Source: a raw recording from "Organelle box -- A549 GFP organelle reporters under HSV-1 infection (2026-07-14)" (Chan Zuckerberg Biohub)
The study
Live A549 human lung adenocarcinoma cells, each well carrying one GFP-tagged organelle marker (six in the experiment), are left uninfected or given mCherry-tagged herpes simplex virus 1 (HSV-1) at MOI 3 and filmed on a spinning-disk confocal.

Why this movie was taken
It is one of 32 infected fields (wells C4, D4) for GFP-MAP1LC3B, a marker for autophagosomes; 18 uninfected fields (A4, B4) are the control. The collection allows organelle markers to be compared with and without virus. It was not chosen for what it shows and may be uneventful. Four panels of one field: top left, GFP-MAP1LC3B (maximum projection, which may not span the full cell depth); top right, label-free phase; bottom left, viral mCherry, which fills infected cells; bottom right, Hoechst (DNA). The last three are single planes. Six frames, at 0, 3, 6, 9, 12 and 15 h after virus was added; 0.351 µm per pixel. Contrast is fixed, fluorescence is shown with gamma 0.7, and the brightest parts can saturate. Bleaching, drift and focus are uncorrected. Cells can move, divide or detach unseen between frames.

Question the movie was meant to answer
Do the MAP1LC3B signal, cell shape, nuclei and viral mCherry change over 15 h after virus is added, and if so, when and in which cells?

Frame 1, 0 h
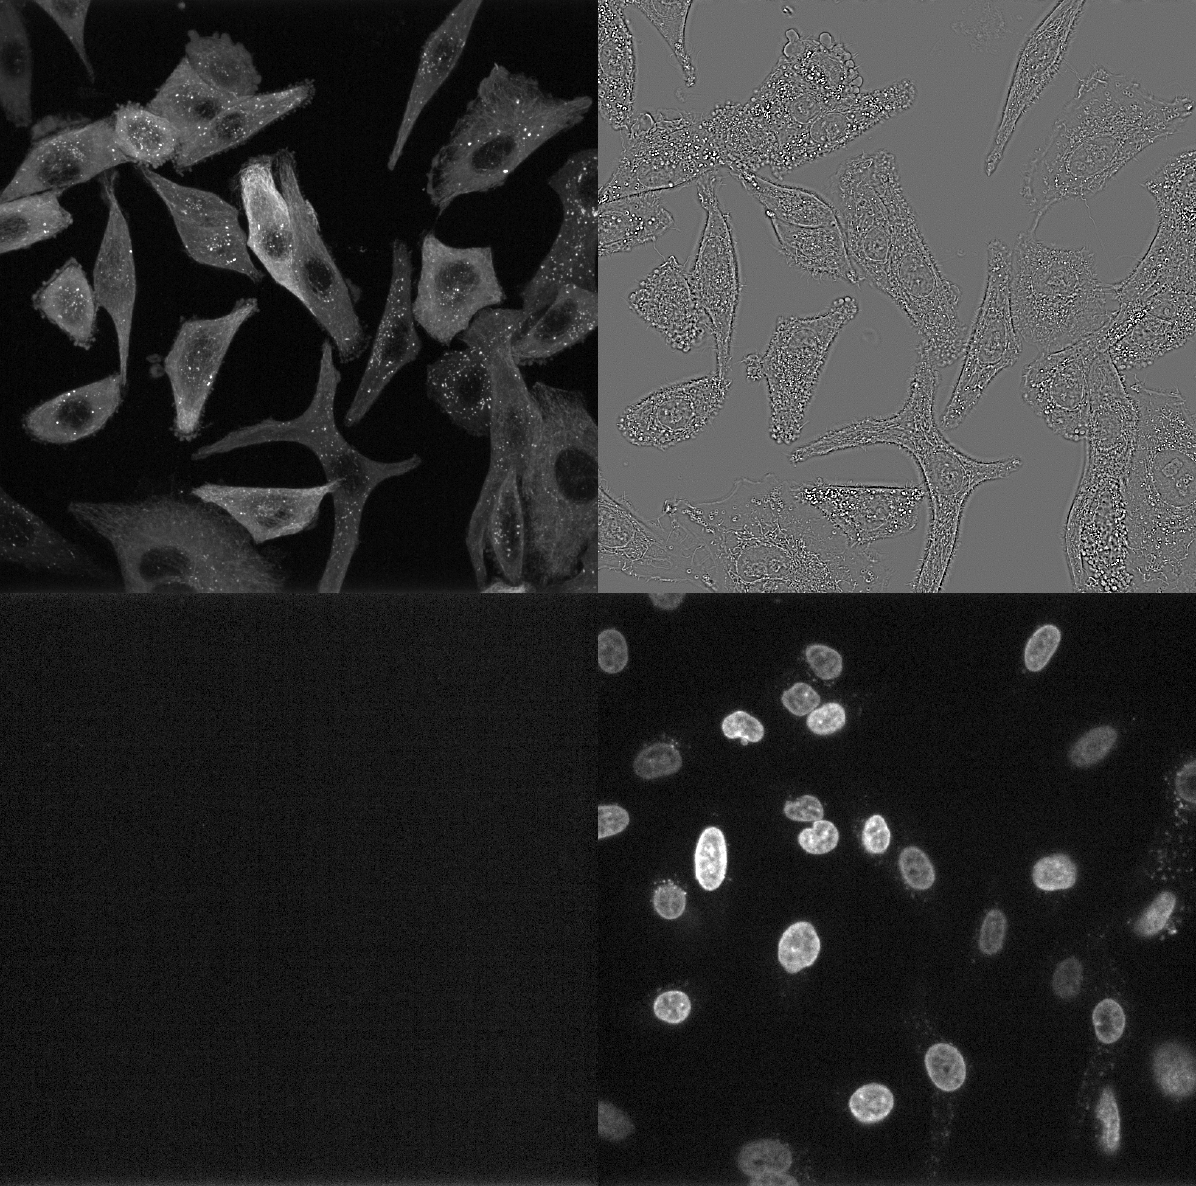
These A549 lung carcinoma cells are running basal autophagy, the recycling pathway in which LC3B is lipidated onto membranes that enclose cargo and later fuse with lysosomes. GFP-MAP1LC3B reports both of its pools: the diffuse haze is mostly unlipidated protein, while the bright puncta in many cells are probably autophagosomes, although GFP aggregates can look similar. Puncta number and overall brightness differ widely between neighbours, so each cell has to be judged against its own start.

HSV-1 is known to fuse with the host cell, send its capsid along microtubules to a nuclear pore, and express and replicate its genome in the nucleus. In other cells, infection can trigger autophagy, while viral ICP34.5 blocks it by binding Beclin 1, so LC3B could move either way. Puncta alone cannot separate faster formation from slower clearance.

At this point no cell shows viral mCherry above background, as expected before viral genes are expressed; this does not tell us which cells have taken up virus. The cells are subconfluent and attached, spread or spindle-shaped, several with ruffled or blebbed margins. Their nuclei are mostly smooth ovals with textured chromatin, a few lobed or indented, and most exclude much of the GFP-LC3B. This is the pre-expression baseline.

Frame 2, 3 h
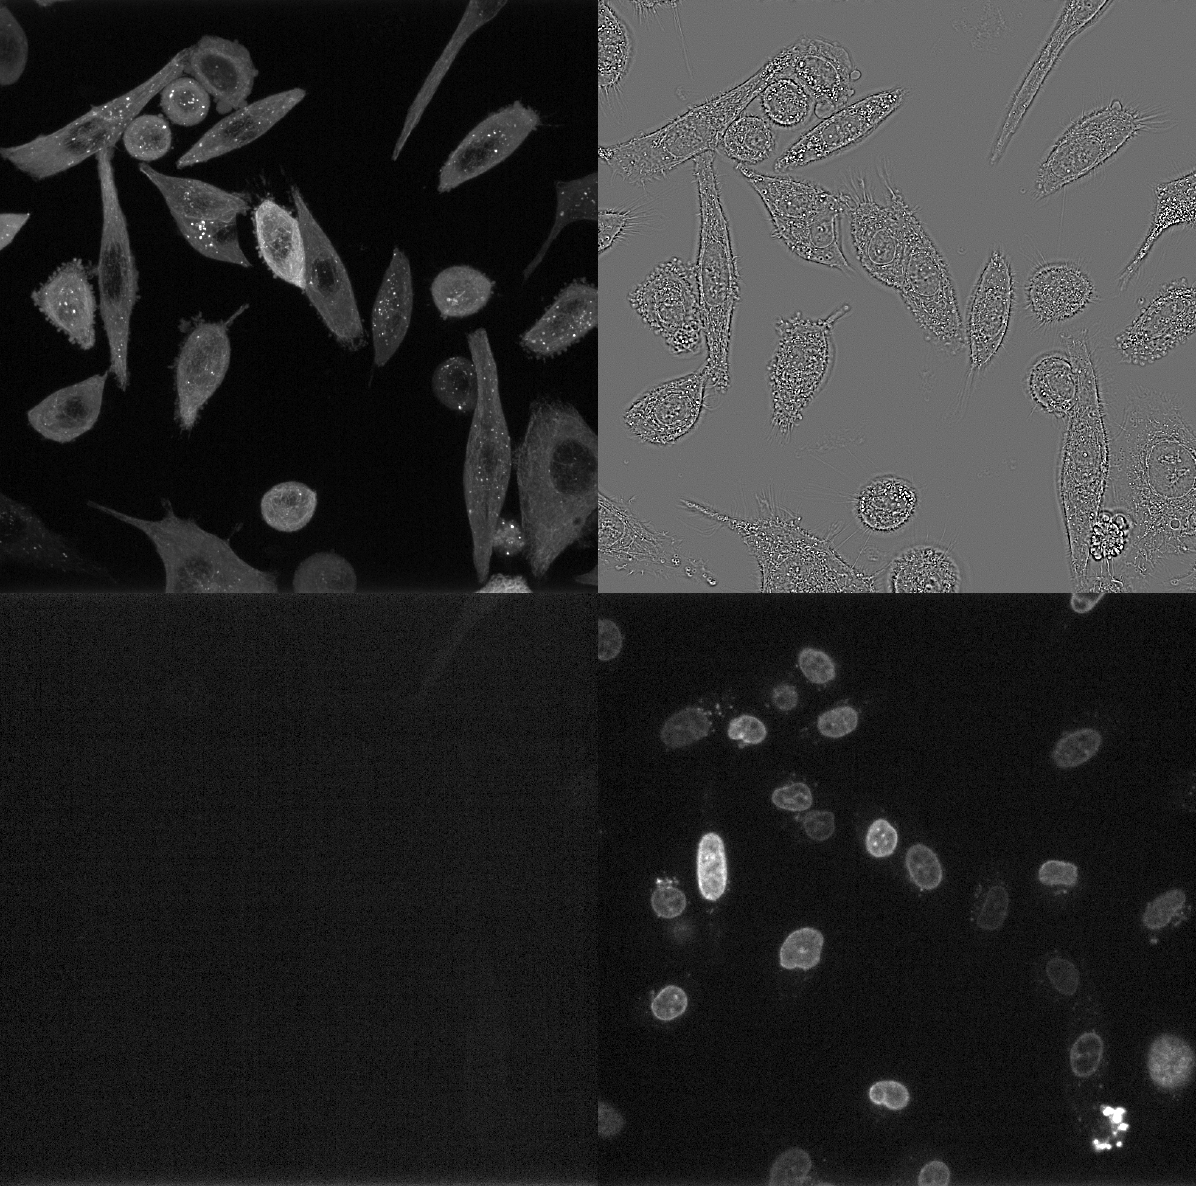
The infected cells are losing their spread shape. Cells that were polygonal or broad have pulled in to spindles or near-spheres, trailing fine retraction fibres where adhesions held, and cell cover falls from about half of the field to a third. Uninfected fields of the same experiment spread further over this interval, so contraction probably follows exposure to virus; whether the inoculum alone could cause it is untested here. Most rounded cells keep intact interphase nuclei, which argues against mitosis.

Viral mCherry is just detectable in the long spindle at the upper right edge, with fainter traces in the lower-right spindle, a cell at the right edge and a rounded cell in the upper cluster. The first spindle's evenly textured DNA, partly outside the field, already has a bright rim crossed by a septum, perhaps an early viral replication compartment. Most others contract without visible mCherry, so shape change precedes detectable expression or does not depend on it.

One cell at the lower right has its DNA broken into compact, bright clumps within a blebbed body, typical of apoptosis; its trigger is unknown.

LC3B responds unevenly: some contracting cells have lost puncta, while the lower member of an apposed pair gathers larger ones beside its nucleus. Uninfected fields also lose puncta at this step, so the overall fall is not specific to infection, and rounding may move puncta out of the projected depth.

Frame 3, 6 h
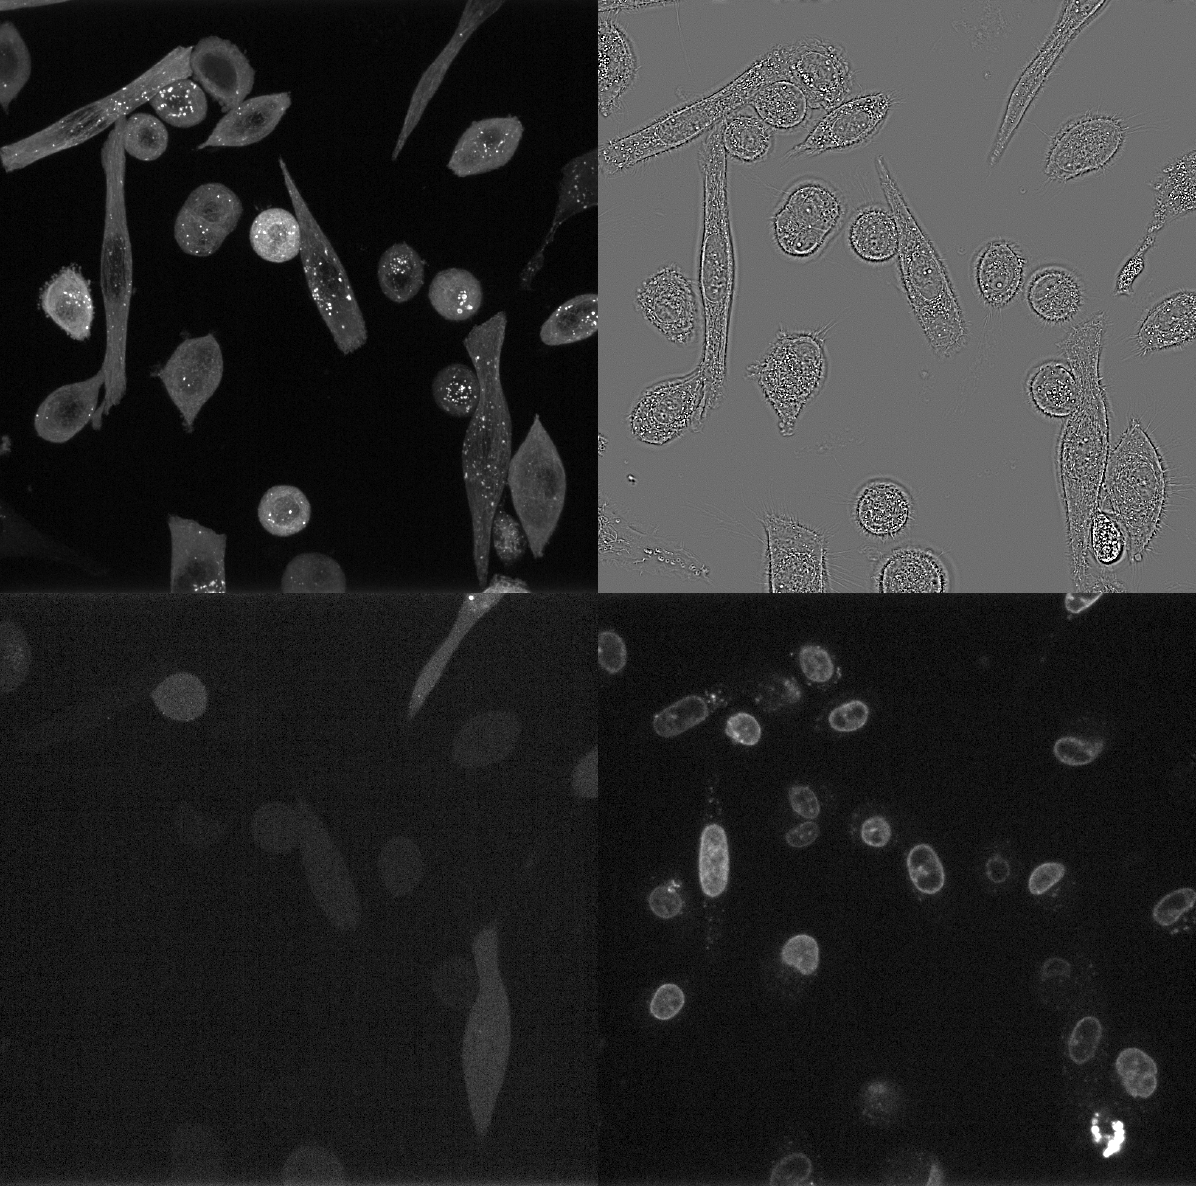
Viral gene expression is now widespread but out of step. mCherry fills about fifteen cells, brightest in those that showed traces at 3 h: the upper-right spindle, which also has a bright body at its nucleus, the lower-right spindle, the right-edge cell and a rounded cell in the upper cluster. In other cells under a common protocol, HSV-1 expression onset also varies by more than 3 h [PMC5671993].

LC3B is collecting into puncta in many of these cells: the central spindle, the lower-right spindle and several rounded cells carry more or brighter ones than at 3 h. Faster formation or blocked clearance would both fit. The link is loose, since some rounded cells have large clusters without detectable mCherry, perhaps infected but below detection, or simply stressed.

Contraction continues in cells without clear mCherry too: the large flat cell at lower right is now a spindle with few puncta, and the apposed pair, with mCherry only just detectable in one member, has rounded up.

In the mCherry-positive central spindle, upper-right oval and upper-left spindle, DNA has a sharper rim around a dimmer interior, possibly chromatin pushed outward by viral replication compartments, though focus could contribute.

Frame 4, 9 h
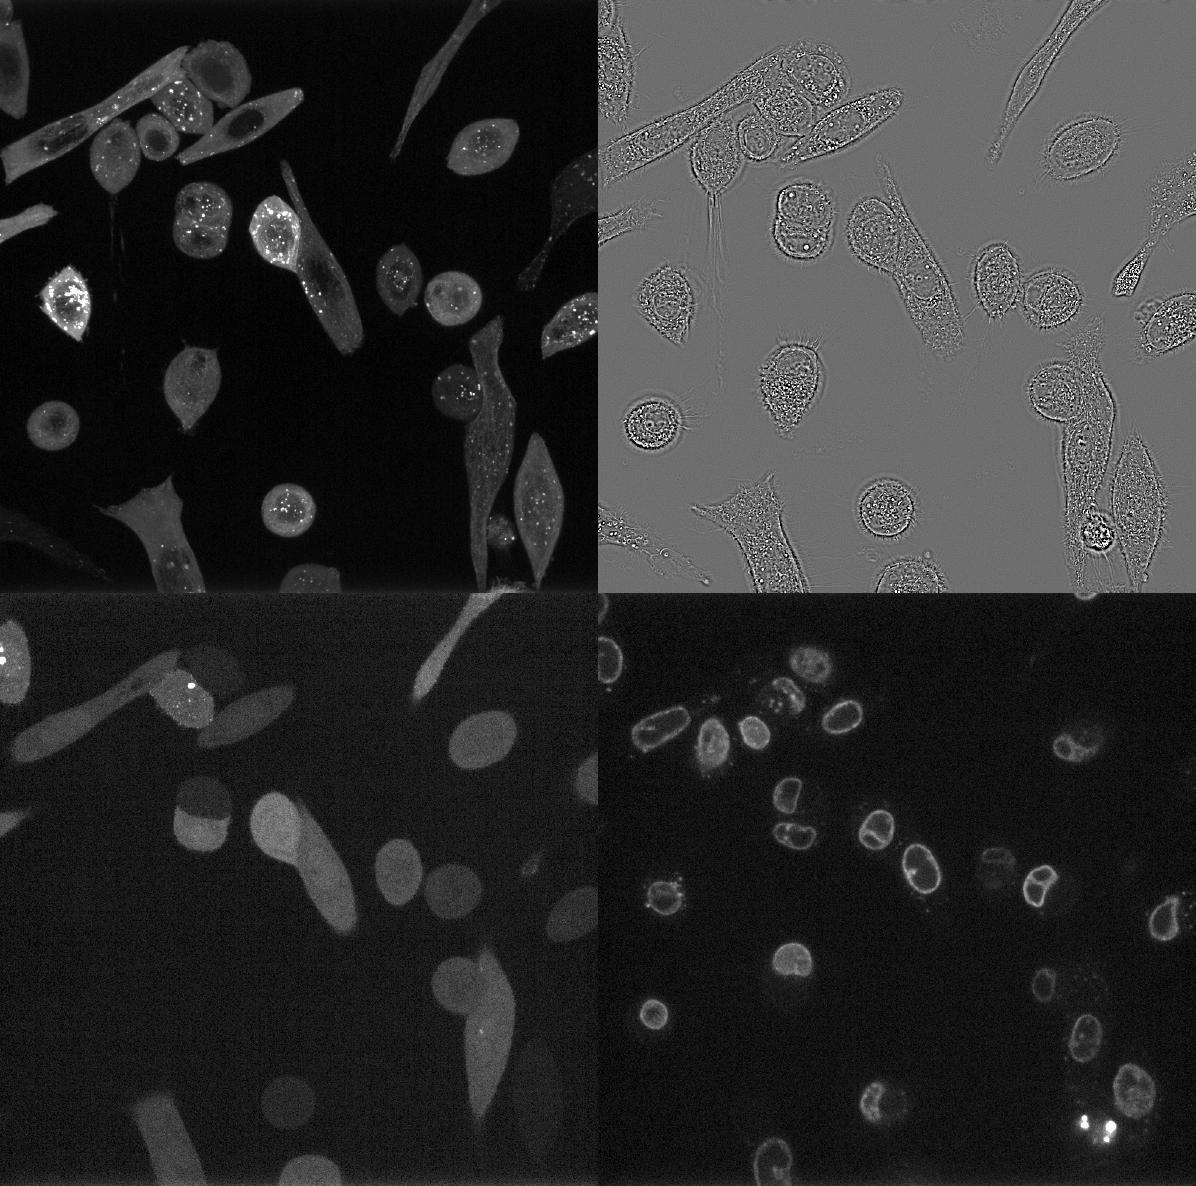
Infection has moved into a replicating phase. mCherry now fills about twenty cells, and late starters have caught up with the upper-right spindle. DNA in many of these cells has become a thin rim, in some with internal septa, around Hoechst-poor spaces, clear in the central spindle and its rounded neighbour. This strengthens the 6 h suggestion that viral replication compartments are displacing host chromatin, as described in other HSV-1-infected cells [PMC6832731]. Some mCherry-negative nuclei remain evenly textured, but the left cell with the densest LC3B clusters already has rimmed DNA, so nuclear change can precede detectable mCherry. Bright mCherry bodies now lie within the nuclear outline of the upper-left edge cell and the upper cluster cell.

The apposed pair differ sharply in mCherry across their border, confirming separate cytoplasms infected or expressing out of step.

LC3B does not simply follow mCherry. The central spindle has lost most of its large puncta, and the large cluster in the rounded cell right of centre has dispersed, as mCherry rose; faster clearance or viral suppression of autophagy could explain this. Yet the faintly positive lower-right flat cell gained puncta, and the left cell with dense clusters shows no mCherry.

The long mCherry-negative cell at left has retracted into an oval on fibres, so rounding still occurs without detectable expression.

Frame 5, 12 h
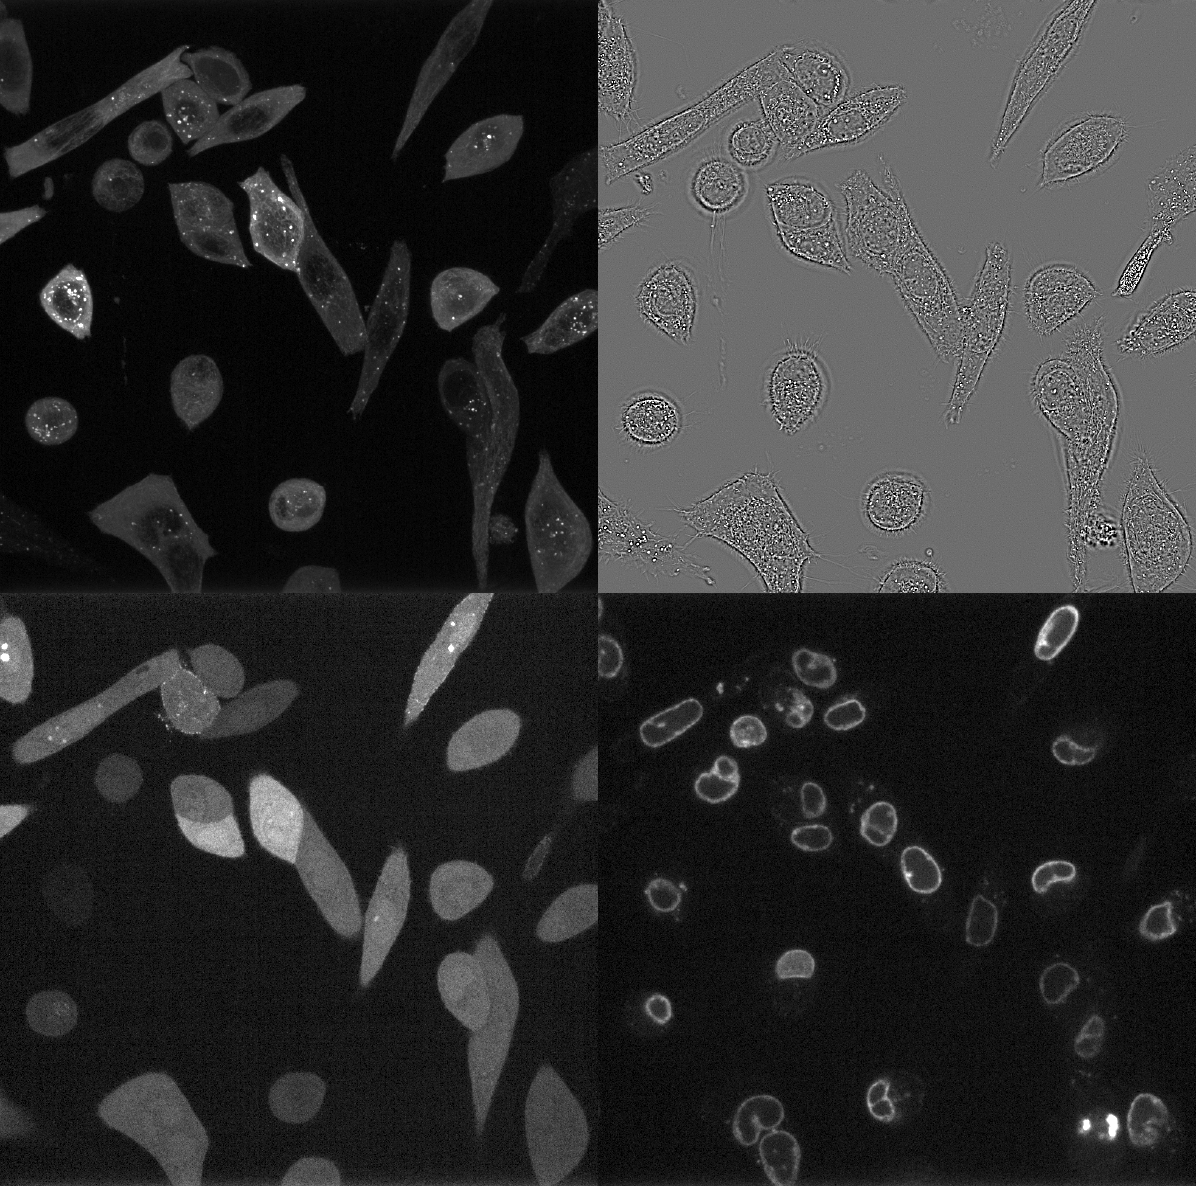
Infection has reached nearly every cell. The rounded cell on retraction fibres, the small round cell at left and, barely, the left cell with the densest LC3B clusters now show mCherry, so these were probably infected but below detection. The first cell's evenly stained DNA has become a rim with Hoechst-poor interiors as mCherry appeared, and the small round cell's rim has sharpened. Two cells still lack both mCherry and this remodelling: an oval left of centre and a small round cell in the upper cluster.

Some infected cells have partly re-extended: the apposed pair and their bright neighbour are angular again, and an oval right of centre is now a spindle. Contraction is therefore not a one-way path to detachment in every infected cell. The recovery is modest, since cells still cover only about 30% of the field, against about half at the start, whereas uninfected cells have spread to more than three quarters.

LC3B puncta have thinned in the apposed pair, the upper cluster cell and the upper-right oval, but increased in the small round cell at left, consistent with staggered autophagy responses.

mCherry spots now line the cluster cell's margin and the upper-right spindle's edge, and a few lie beyond the cluster cell, between it and its negative neighbour, possibly virus-derived material or labelled membrane; resolution cannot identify virions.

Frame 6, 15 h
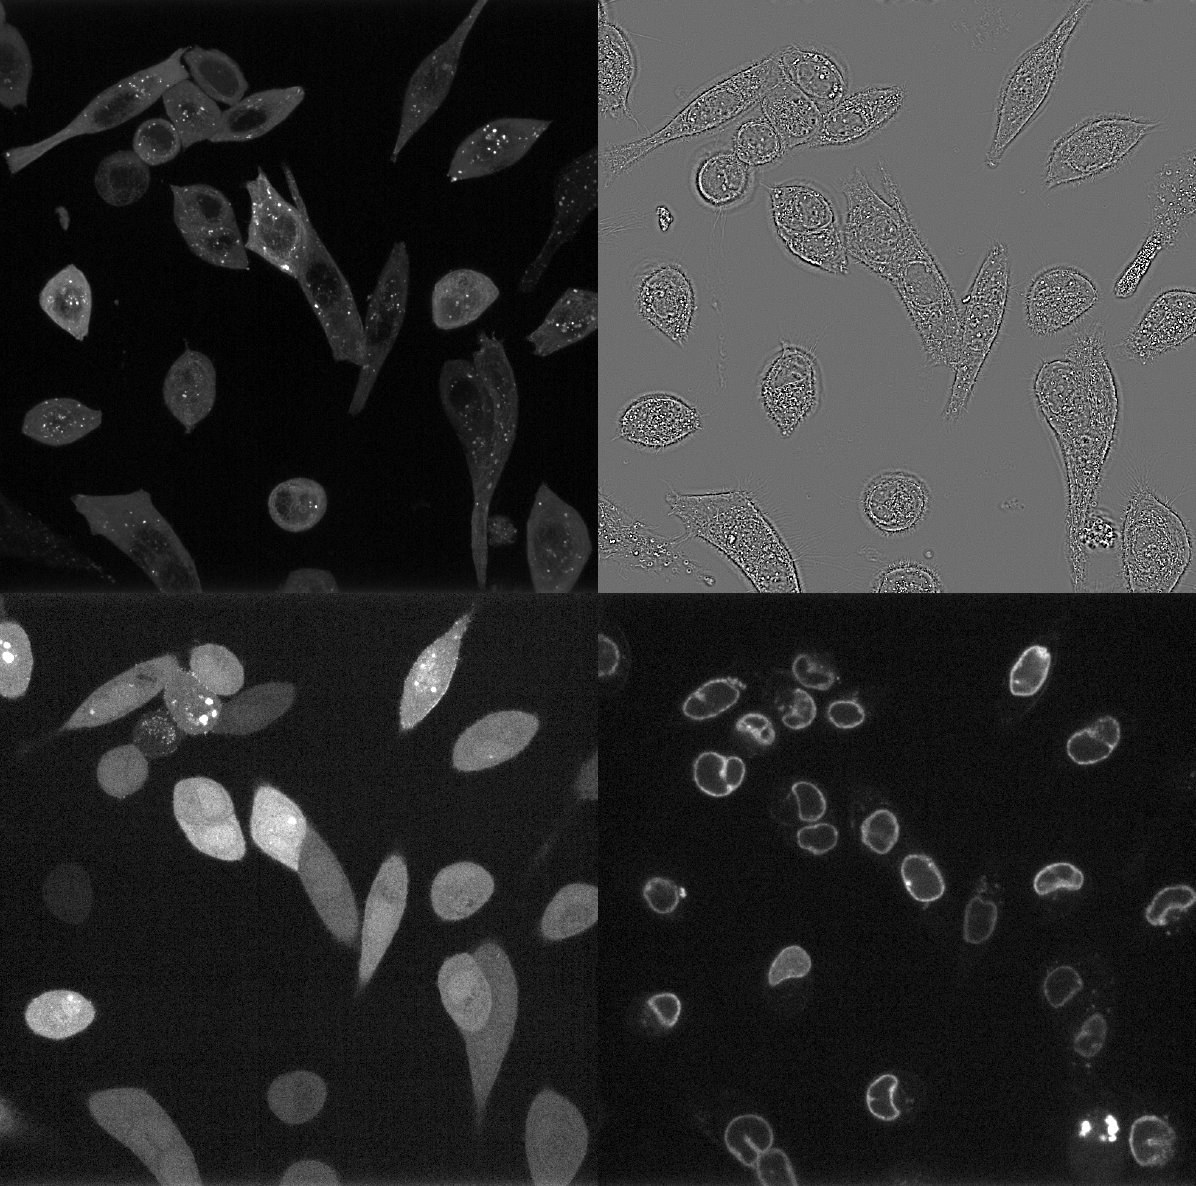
Infection is now in an advanced phase, with laggards catching up quickly. The small round cell at left has gone from faint mCherry to among the brightest while re-extending into an oval, and the dimmer member of the apposed pair is now close to its partner. Some early starters, such as the central and lower-right spindles, have levelled off at a moderate brightness. Bright mCherry bodies have enlarged in the upper-left edge cell and become more numerous in the upper cluster cell and the upper-right spindle. They lie inside the Hoechst rim in these single planes, possibly sites where tagged viral protein accumulates or assembles.

Hoechst-poor spaces now look larger and simpler, separated by curved septa, in the lower round cell and the upper-right oval, as expected if replication compartments expand and merge.

LC3B still has no common direction: puncta thin in the left cell with dense clusters, though its mCherry stays barely detectable, but enlarge in the upper-right oval, appear in the small round cell of the upper cluster and cluster beside the nucleus in the upper-left spindle.

That small round cell has only now gained faint diffuse mCherry with brighter specks, and its DNA has opened into septate, Hoechst-poor spaces. Together these favour its own late infection over material merely passed from its neighbour.

The oval left of centre keeps even chromatin and no mCherry, so it is probably uninfected or stalled early.

